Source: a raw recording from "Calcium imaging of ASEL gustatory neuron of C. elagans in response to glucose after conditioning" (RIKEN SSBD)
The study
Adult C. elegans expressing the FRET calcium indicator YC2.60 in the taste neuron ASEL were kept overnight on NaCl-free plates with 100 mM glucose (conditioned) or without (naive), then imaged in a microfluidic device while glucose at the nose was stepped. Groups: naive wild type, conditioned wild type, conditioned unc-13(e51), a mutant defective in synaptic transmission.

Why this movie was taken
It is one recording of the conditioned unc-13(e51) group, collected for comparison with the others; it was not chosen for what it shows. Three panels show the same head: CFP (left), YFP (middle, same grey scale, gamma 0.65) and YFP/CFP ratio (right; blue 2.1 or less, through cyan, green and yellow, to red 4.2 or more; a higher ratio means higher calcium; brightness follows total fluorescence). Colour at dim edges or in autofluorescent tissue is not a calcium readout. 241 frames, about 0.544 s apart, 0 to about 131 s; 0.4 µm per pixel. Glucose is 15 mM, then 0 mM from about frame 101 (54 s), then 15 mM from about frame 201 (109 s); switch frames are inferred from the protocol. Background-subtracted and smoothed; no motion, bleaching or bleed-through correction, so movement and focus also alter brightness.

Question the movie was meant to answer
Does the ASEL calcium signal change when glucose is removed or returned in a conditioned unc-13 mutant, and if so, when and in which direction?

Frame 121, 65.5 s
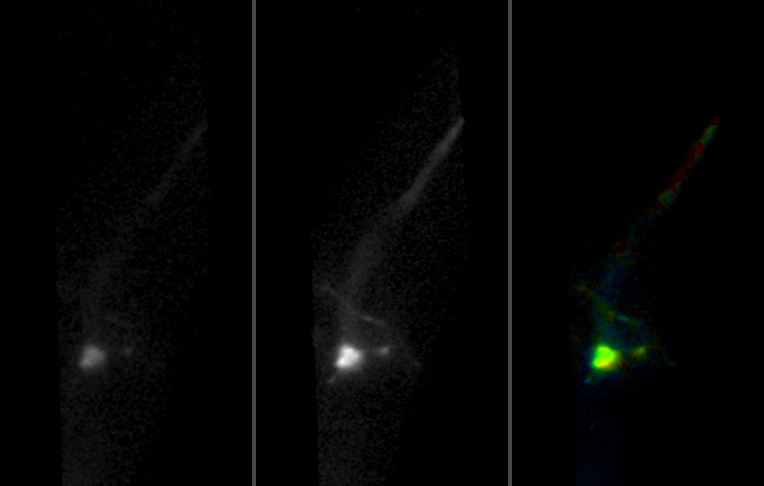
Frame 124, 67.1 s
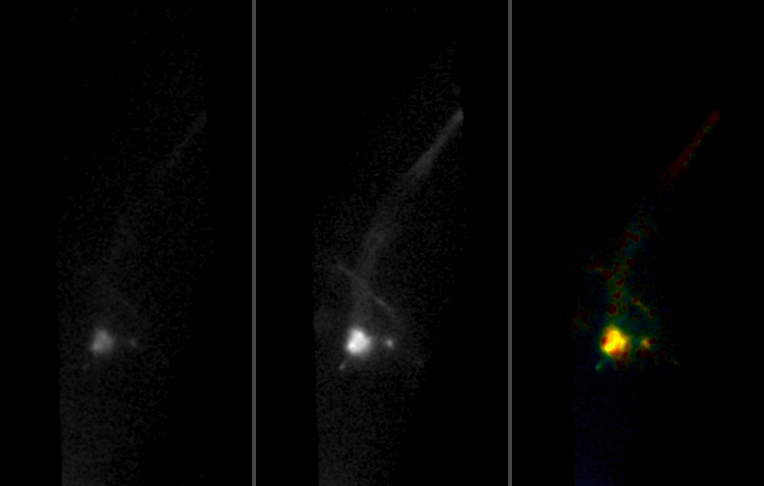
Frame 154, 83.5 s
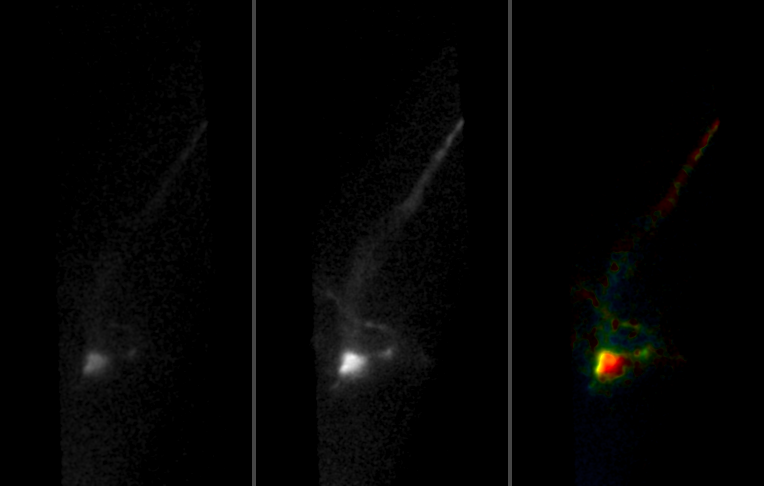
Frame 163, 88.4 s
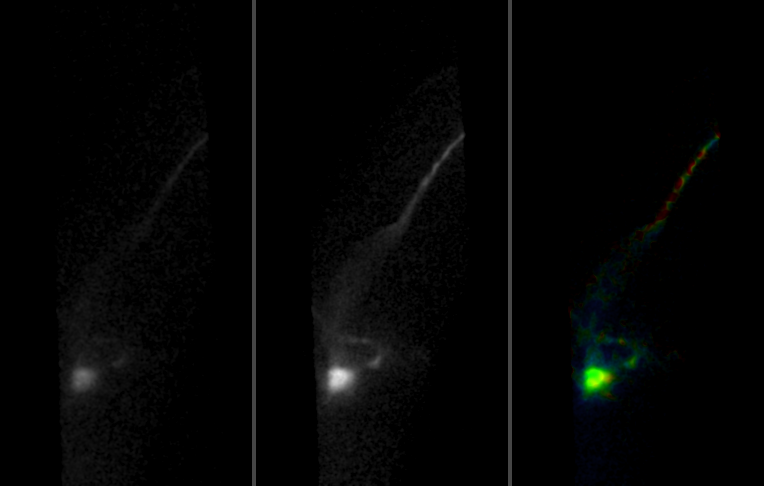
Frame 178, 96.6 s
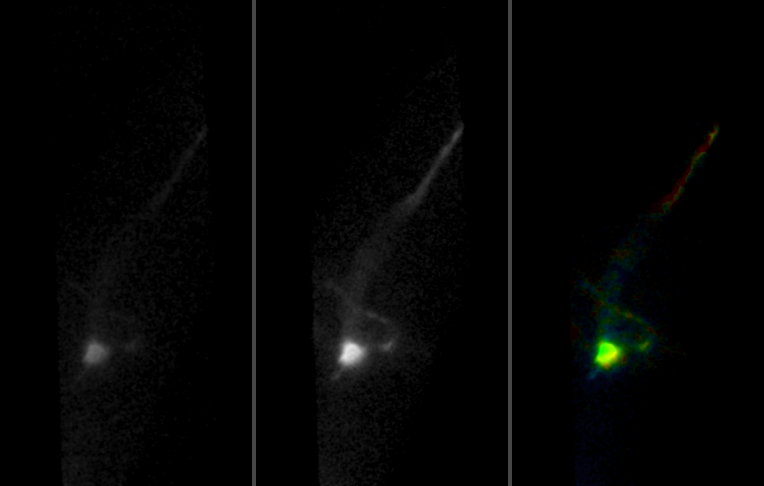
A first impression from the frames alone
Calcium rises at glucose removal and then stays on a raised floor for about 53 s without UNC-13. Seen: the ratio reaches a trough near 54.0 s, turns up between 54.6 and 55.1 s, within about a frame of the inferred switch, and stays above about 45% of the scale until about 107 s. CFP dims as YFP brightens. The notes report the same onset in four of five compared recordings. Known: ASEL is an ON cell for NaCl, so an OFF-type response to glucose in the same cell is notable, and unc-13 mutants have severely reduced synaptic transmission. Inference: glucose removal, or the accompanying osmotic or flow change, depolarises ASEL directly or through peptides or gap junctions. Spontaneous rises near 5 s and 45 s were as steep, so this trace alone is not proof.

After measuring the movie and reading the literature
Taste neuron switches on when sugar is removed
In 3 of 4 worms with crippled synaptic release, calcium in one taste neuron rose within about a second of the estimated time that sugar was removed, as the study's own paper already reports.

The tests that would decide the cause (sham, osmotically matched and randomly timed switches) cannot be run on this dataset, and the switch frame itself is inferred. What follows concerns timing, not mechanism.

ASEL normally responds to rising ion concentration (source paper). The first reader saw it rise when glucose was removed in an unc-13 animal and stay high until about the return. The pixels agree. The recomputed YFP/CFP ratio bottoms at 2.45 at frame 100 and reaches 3.75 by frame 105. CFP dims to 0.77x and YFP brightens to 1.14x; the axon spot follows, while posterior tissue stays near 1.0. Four region definitions give the same rise. The ratio stays above 45% of the scale until frame 202.

This animal alone is modest evidence. Earlier rises were as steep, earlier peaks reached 3.91, and 60% of frames before the switch were above the same line. Its rise gives p = 0.03 under circular shifting, its plateau p = 0.008, and its fall at return p = 0.17. With the paper's baseline its peak is only 1.17, against 1.78-2.13 in the clear responders.

The group carries the claim: 3 of 4 unc-13 animals and 5 of 6 animals overall start at frames 101-102. Alignment remains significant with this movie left out: p = 0.004 for the other three unc-13 animals, 0.00005 for the other five. One unc-13 animal, number 5, goes against it: it falls at the switch, rises late and has no significant plateau (p = 0.25). Naive wild type 7 responds, but then decays. Falls at glucose return are only loosely aligned (p = 0.045 in unc-13, 0.019 in all six).

The best reading is a calcium rise in ASEL timed to glucose removal that persists when UNC-13-dependent release is disrupted (about 90% for the group). Whether glucose, flow or osmolarity is the trigger is untested here, though the paper adjusted osmolarity with glycerol. Whether ASEL senses it directly, or through peptides or gap junctions, is also untested.

The source paper, PMC10503759, opened in checks, states the result: ASEL responds to a glucose decrease, calcium stays high while glucose is low, unc-13 animals (n = 12) respond at the wild-type level, and synaptic transmission is not required, with a caveat for neuropeptides. Captions place this in Fig 2C and 2D, which I could not view. Further searches found nothing closer. Large fluctuations before the switch in two unc-13 animals also occur in conditioned wild type 6, so they support no mutant effect. Nothing new remains: this is the intended result of the recording, already published.

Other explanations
1. Spontaneous rise coinciding with the switch, in this animal only: about 15%. For: equally steep earlier rises near frames 10 and 82; p = 0.03. Against: plateau p = 0.008, and alignment with four other animals.
2. Flow, valve or osmotic change as the cause (a real calcium change, different stimulus): about 10-15%. Needs sham and osmotically matched switches; not in the dataset, so untested. Methods adjusts the imaging buffer to 350 mOsm with glycerol, which weakens osmolarity if each buffer was adjusted separately; it does not address flow. The ratio is lower after glucose return in all six animals, unlike a rise at every switch, but that fall is loosely timed (frames 195-209).
3. Motion, focus or processing: about 3%. Correlations with position are 0.13 and -0.20; four region definitions agree.
4. Peptide or gap-junction input rather than direct sensing: about 25% as at least a contributor; needs unc-31 and innexin mutants, untested. This overlaps the main explanation.

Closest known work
PMC10503759 (opened, parts read; the source paper): same cell, sensor, mutant, stimulus, direction, persistence and conclusion; it gives group averages, this is one animal. Nothing is left as new in the finding. Abstracts only, not opened: PMC6401061 (all-or-none ASEL depolarisation to NaCl; different stimulus); PMC6333676 (ASEL/ASER and NaCl changes; different stimulus); PMC5399755 (behaviour on osmotic upshift; bears on rival 2); PMC4577979 (ASEL as a secondary odour-responding neuron driven by signals from other sensory neurons; bears on rival 4).

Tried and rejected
Could the processing have made it? Frames are single time points, not projections or averages; smoothing is spatial, so it cannot create a rise in time. Colour clipping and gamma were bypassed by using the grey panels; saturation, background and region size were varied without effect. No motion, bleaching or bleed-through correction was applied, so absolute ratios are not trusted. The switch frame is inferred, not logged. Sham, randomised-switch and osmotic controls and unc-31 or innexin mutants could not be run. The fall at return was tested and is weak, so no claim rests on it. Falls before frame 201 (animal 10 from about frame 191) were not called anticipatory because the switch time is inferred.

